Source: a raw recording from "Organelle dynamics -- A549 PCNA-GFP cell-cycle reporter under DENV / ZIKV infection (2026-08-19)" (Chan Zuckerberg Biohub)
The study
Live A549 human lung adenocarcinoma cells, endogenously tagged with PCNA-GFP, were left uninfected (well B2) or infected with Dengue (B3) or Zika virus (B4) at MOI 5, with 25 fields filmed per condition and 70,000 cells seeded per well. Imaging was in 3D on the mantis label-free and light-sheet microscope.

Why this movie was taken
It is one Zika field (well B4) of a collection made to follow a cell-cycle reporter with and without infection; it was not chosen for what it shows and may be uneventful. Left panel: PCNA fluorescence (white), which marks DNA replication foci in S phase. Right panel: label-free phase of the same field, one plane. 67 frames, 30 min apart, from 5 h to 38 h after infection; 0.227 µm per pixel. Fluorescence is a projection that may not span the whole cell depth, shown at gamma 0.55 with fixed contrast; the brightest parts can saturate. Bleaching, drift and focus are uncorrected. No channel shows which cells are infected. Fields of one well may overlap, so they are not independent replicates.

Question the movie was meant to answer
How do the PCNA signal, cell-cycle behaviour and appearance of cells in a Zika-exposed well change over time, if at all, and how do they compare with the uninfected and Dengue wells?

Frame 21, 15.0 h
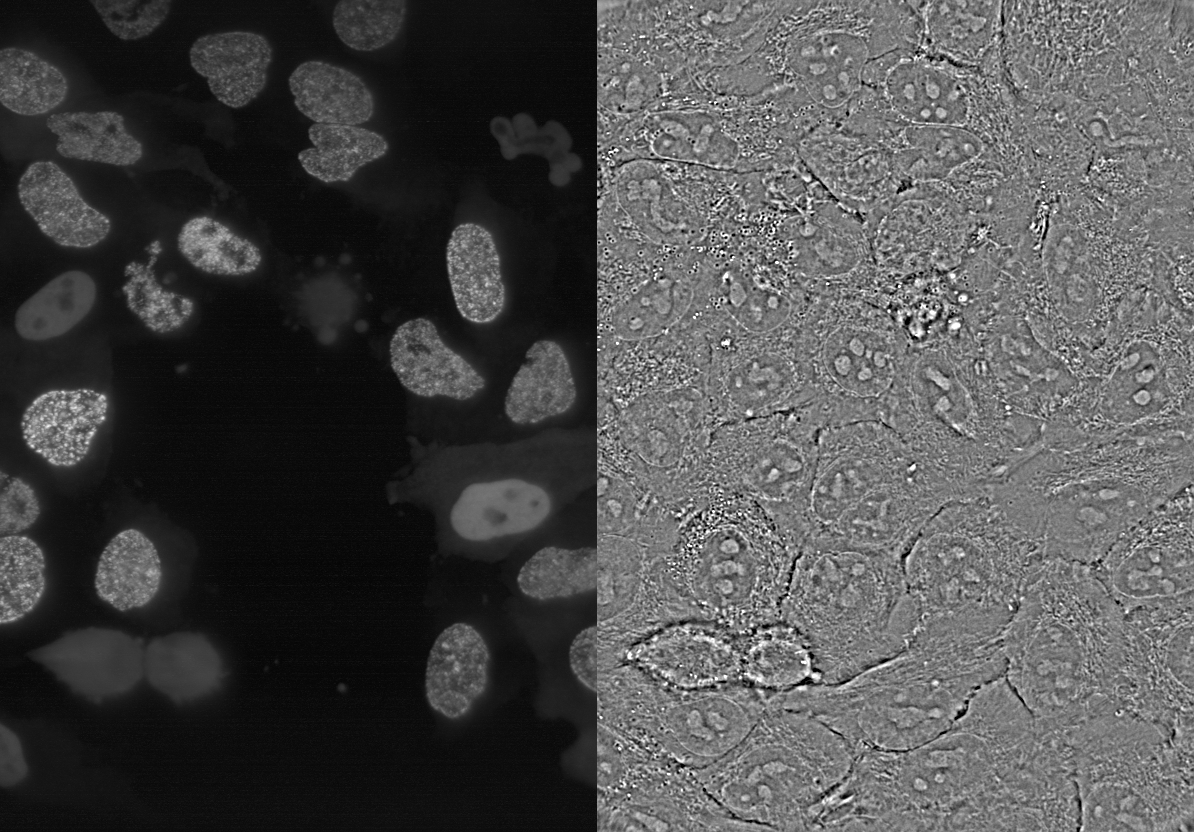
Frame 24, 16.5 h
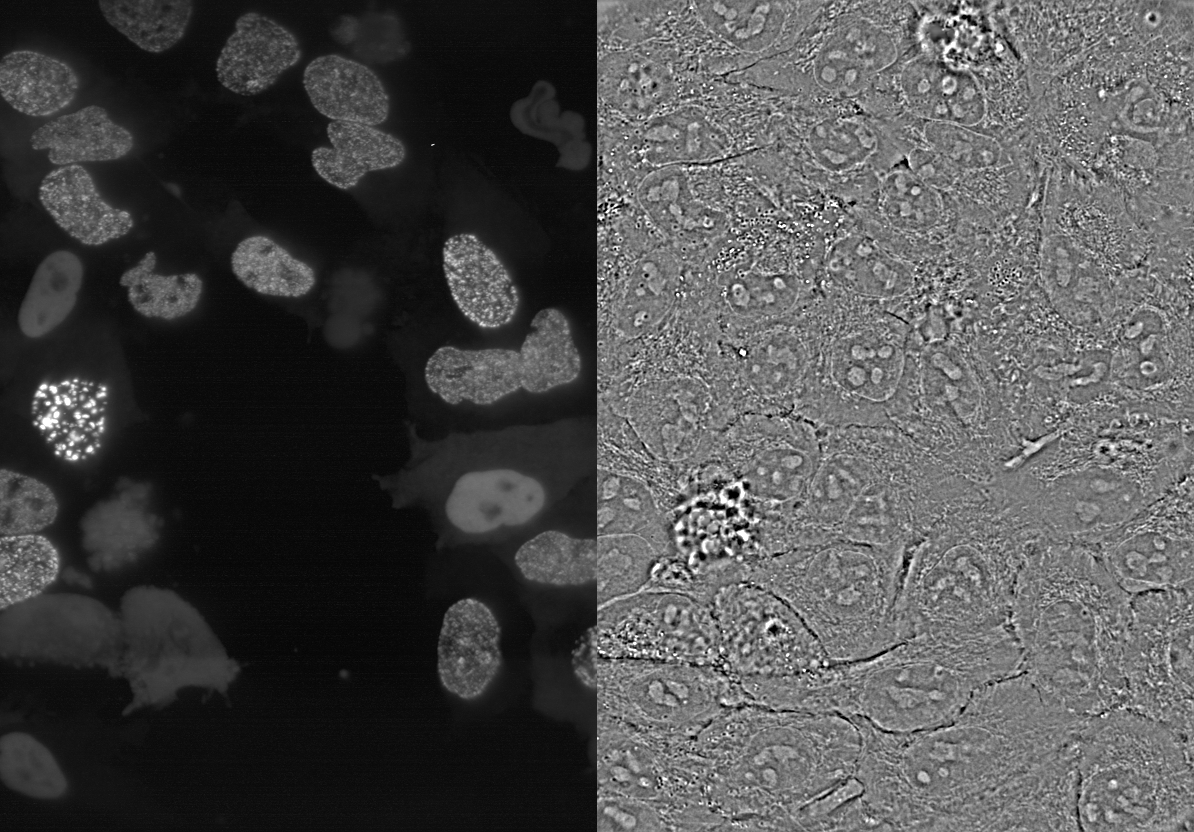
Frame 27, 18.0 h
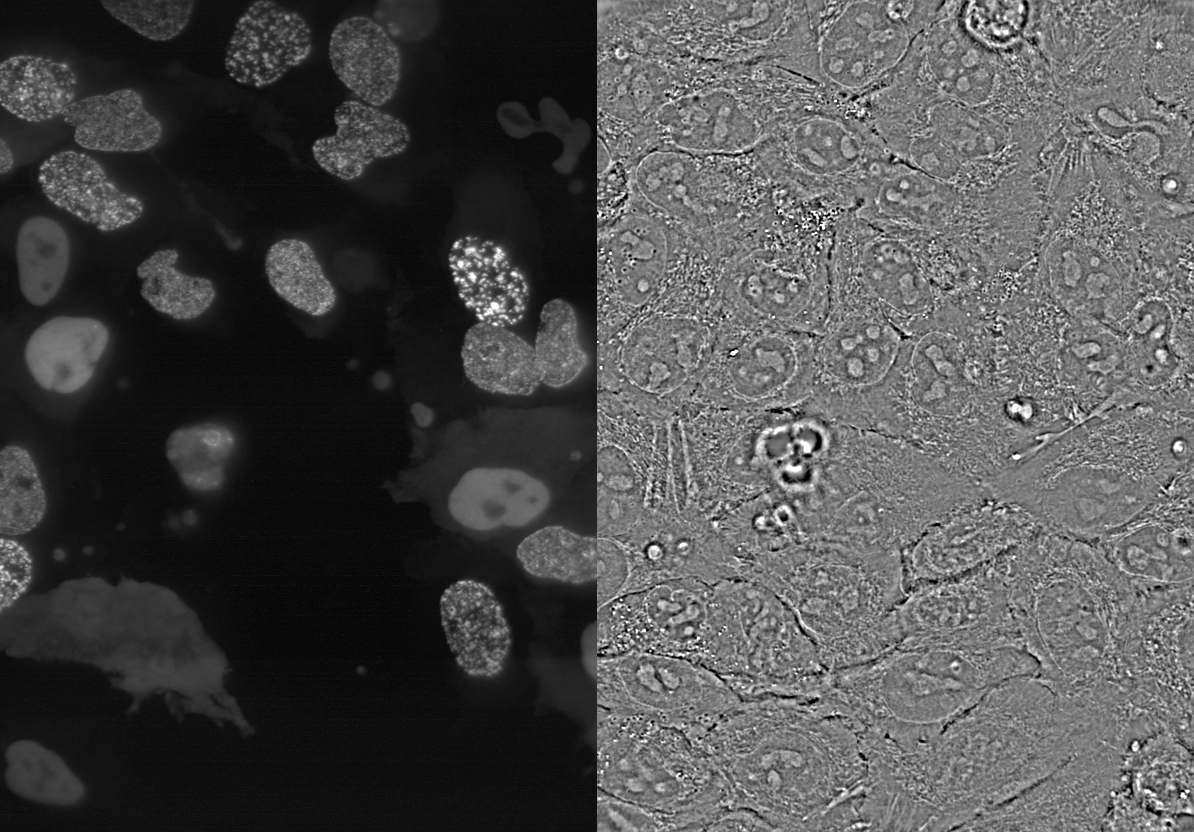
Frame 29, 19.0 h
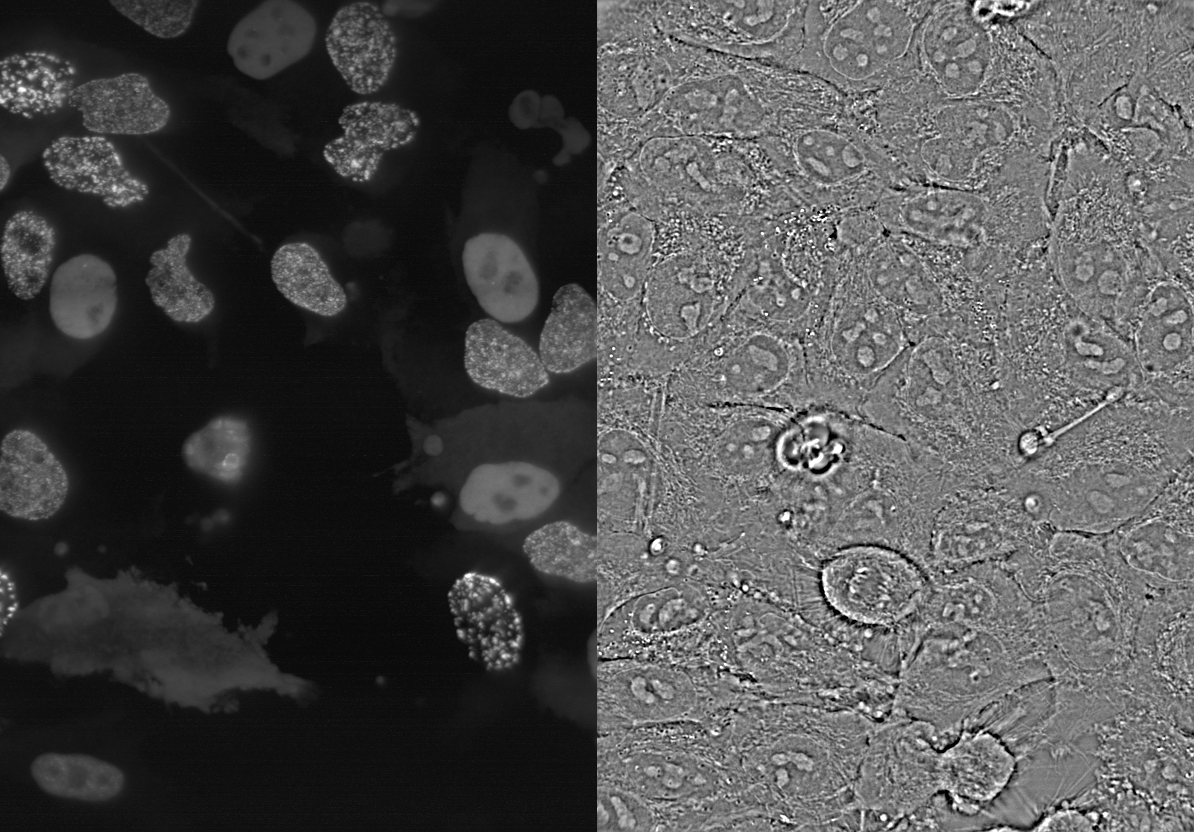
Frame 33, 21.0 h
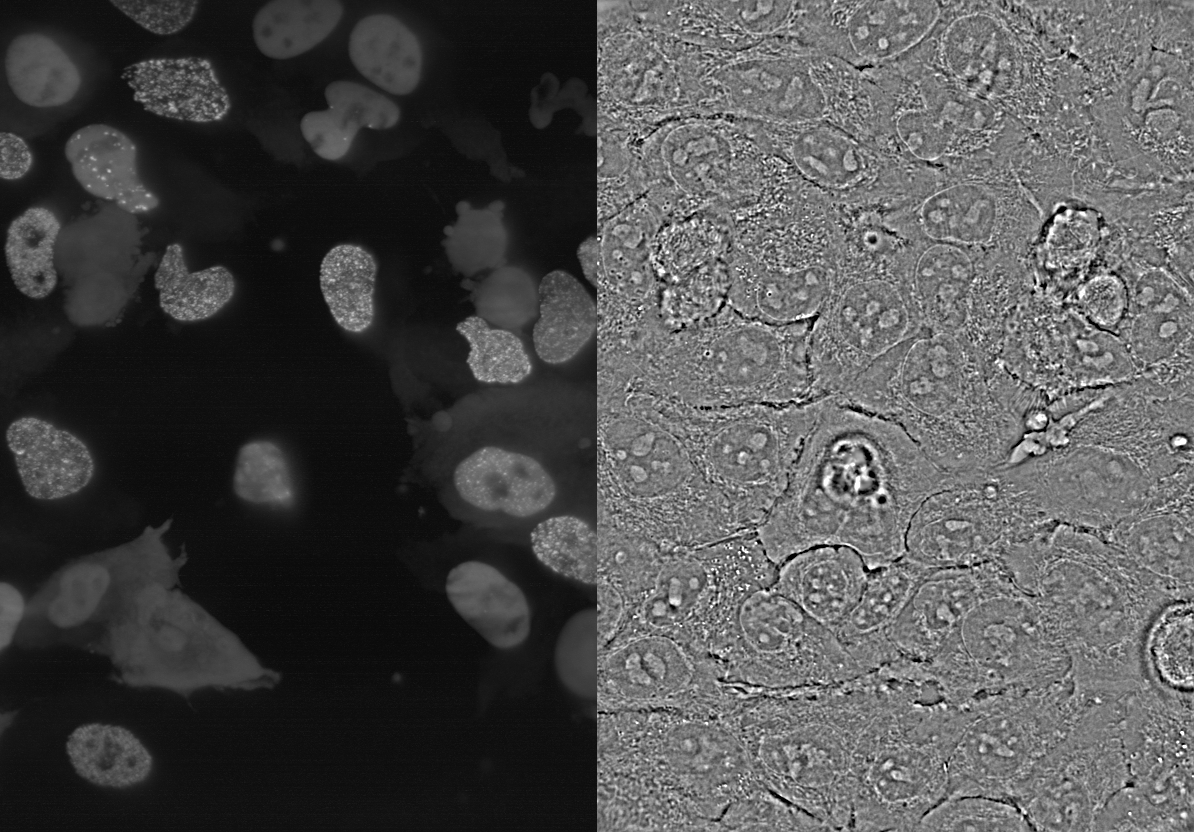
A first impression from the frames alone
Weak nuclear PCNA appears only after a cell has passed through mitosis; undivided neighbours keep a sharp nucleus-cytoplasm difference. Frames: daughters of the first mitosis (about 6 h) regain visible nuclear PCNA by about 8.5 h. The pairs born at 15 h and 29 h keep much of their PCNA in the cytoplasm for many hours after flattening, and their nuclei show nucleoli in phase. At the same late times, nuclei that have not yet divided (the left-edge cell in G2 near 29-30 h, the late-S nucleus right of centre at 26.5 h) still retain PCNA strongly. The lower right pair recovers better, so families differ. Knowledge: Zika NS2B3 has been reported to degrade nuclear pore proteins (cited in the notes). Inference: if existing pores were simply being destroyed, interphase nuclei should leak too. A defect seen only after division points instead to faulty rebuilding of pores or envelope at mitotic exit, or to daughters that enter quiescence and fail to retain PCNA. Infection of these cells is unknown, and cytoplasm above or below the nucleus in the projection lowers the apparent ratio.

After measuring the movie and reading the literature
Slow PCNA return to new nuclei, uninfected too
Some newly divided cells in a Zika-exposed well take hours to gather the replication protein PCNA back into their nuclei; a few uninfected cells do the same, and whether Zika makes it commoner is suggested but not shown.

Two results come first because they limit the claim. Slow recovery of nuclear PCNA after division also occurs without virus, in 3 of 21 uninfected families. And the high rate in this field (4 of 5 families) does not repeat in the other Zika field opened (1 of 5). Tests of cause, namely viral antigen, nuclear import, nucleoporins and p21/p27, cannot be run on these movies.

When a human cell divides, its nuclear envelope breaks down and PCNA floods the cytoplasm. Daughters must rebuild nuclei and import it again. The slow daughters are real. In the pair born at 15 h, phase shows nuclei within about 2-3 h while PCNA barely marks them. The right daughter's nuclear/cytoplasmic ratio is 0.9 at 2.5 h and 1.3-1.7 from 7.5 to 23 h; its sister reaches 2.2-2.7. The pair born at 29 h stays at 1.2-1.7 for 5.5 h. The lower-right left daughter reaches 4.9 by 7 h, and a daughter born at 6 h reaches 4 by 3 h. Three late or undivided cells read 4-8, but they are not matched controls, since S/G2 PCNA is more abundant and partly bound to DNA.

An uninfected pair born at 24.5 h closely resembles the 15 h pair: no detectable nuclear signal for hours, 1.1-1.4 at 6 h, 1.6-2.5 at 13.5 h. Uninfected pairs born at 34 and 35.5 h were slow too.

Is it commoner in the Zika well? Pooled, perhaps. Families below 1.7 are 5 of 10 against 3 of 21 (p=0.07), median ratio 1.82 against 2.65 (p=0.04; disc method 0.055). Adjusting for birth time strengthens this (p=0.007-0.013). But families come from two Zika and three uninfected fields of one well each, seeding was unblinded, the cut-off was set afterwards, and the main field supplied the hypothesis. A field difference in crowding, health or light exposure would fit as well. One Dengue family of three was slow.

The projection could produce part of it: cytoplasm over a nucleus lowers the ratio in rounded cells. It does not readily explain low ratios long after flattening. Saturation and repeated frames do not explain it.

The nearest opened paper, PMC5464964, shows PCNA leaving at envelope breakdown and staying low in the nucleus for 8-10 h. PMC7354628 reports nucleoporin damage by these viruses; PMC11379398 a nuclear defect needing mitosis. None opened reports this in infected cells. What is left as new is a suggestion: an excess in one well, cause untested. All 25 fields per well, in 3D with antigen staining, would settle it.

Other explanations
1) Zika exposure slows rebuilding or import after mitosis, on top of a background rate (about 25%). For: pooled and birth-time-adjusted differences; the earliest family in each Zika field was fast; nucleoporin damage and the NS4A-ANKLE2 link are published. Against: main field 4/5 but second field 1/5; one well; infection of cells unknown; uninfected 3/21.
2) Quiescent or low-PCNA daughters (possible contributor, not exclusive). For: no S-phase foci seen in the 15 h pair by 38 h; nuclear PCNA is published to stay low after mitosis and to fall in quiescence. Against: cytoplasmic PCNA is high in the slow daughters, so distribution as well as amount is changed. p21/p27 untested.
3) Projection geometry (contributor). Cytoplasm above or below a nucleus in a rounded cell lowers N/C and could explain some early values, especially the thick 29 h pair. Against as sole cause: the right daughter of the 15 h pair stays at 1.3-1.7 long after flattening. 3D data needed.
4) Chromosome missegregation and lobed nuclei. Seen in the 15 h pair and some others; not sufficient, as lobed uninfected nuclei recover fast. Not counted.
5) Pores destroyed in interphase (under 5%). Three late or undivided cells keep N/C 4-8, but S/G2 PCNA is more abundant and partly DNA-bound, so this is weak evidence.
6) Bleaching, saturation or repeated frames (under 3%): no duplicates, saturation at most 0.15%.

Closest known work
Nearest opened: PMC5464964 (passages read), endogenous mRuby-PCNA. Same: PCNA spreads to the cytoplasm at envelope breakdown, nuclear PCNA stays low 8-10 h after mitosis and falls in quiescence. Differs: no infection, and the passages read do not describe hours of cytoplasmic retention.
PMC7354628 (passages read): DENV and ZIKV alter nucleoporins through NS2B3 in Huh-7 cells. Differs: fixed cells and blots; no live daughters or PCNA in the passages read.
PMC11379398 (passages read): Ankle2-depleted Drosophila cells must pass mitosis to show defective nuclei. Same logic, no virus.
Abstracts only: PMC11796389, PMC11835388, PMC11103583 (ANKLE2, Zika NS4A and nuclear reassembly); PMC13561880 (Nup62 loss in mitosis arrests pore assembly); PMC5180086 (Zika and mitosis abnormalities in neural progenitors).
Left as new: only the family-level spread of PCNA return in these wells, and an unproven Zika-well excess.

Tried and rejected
Phenotype unique to Zika: rejected, 3/21 uninfected families have it. My first draft's view that birth time explains the excess: rejected, adjustment strengthens the difference, and the birth-time trend weakened from rho -0.68 with 12 uninfected families to -0.36 with 21. First-draft count 5/7 v 3/12 replaced by 5/10 v 3/21 after measuring 10 omitted families. Lobed nucleus as sole cause: rejected. Undivided cells as matched control: rejected. Dengue cell lacking nuclear PCNA from 5 to 17 h with no filmed division: cuts against "only after division", but it may have divided before filming; uncounted. Two Zika B_4_0070 families whose daughters died quickly (cleaved f32 and f44) were not measured and showed little nuclear signal; leaving them out lowers that field's slow count.

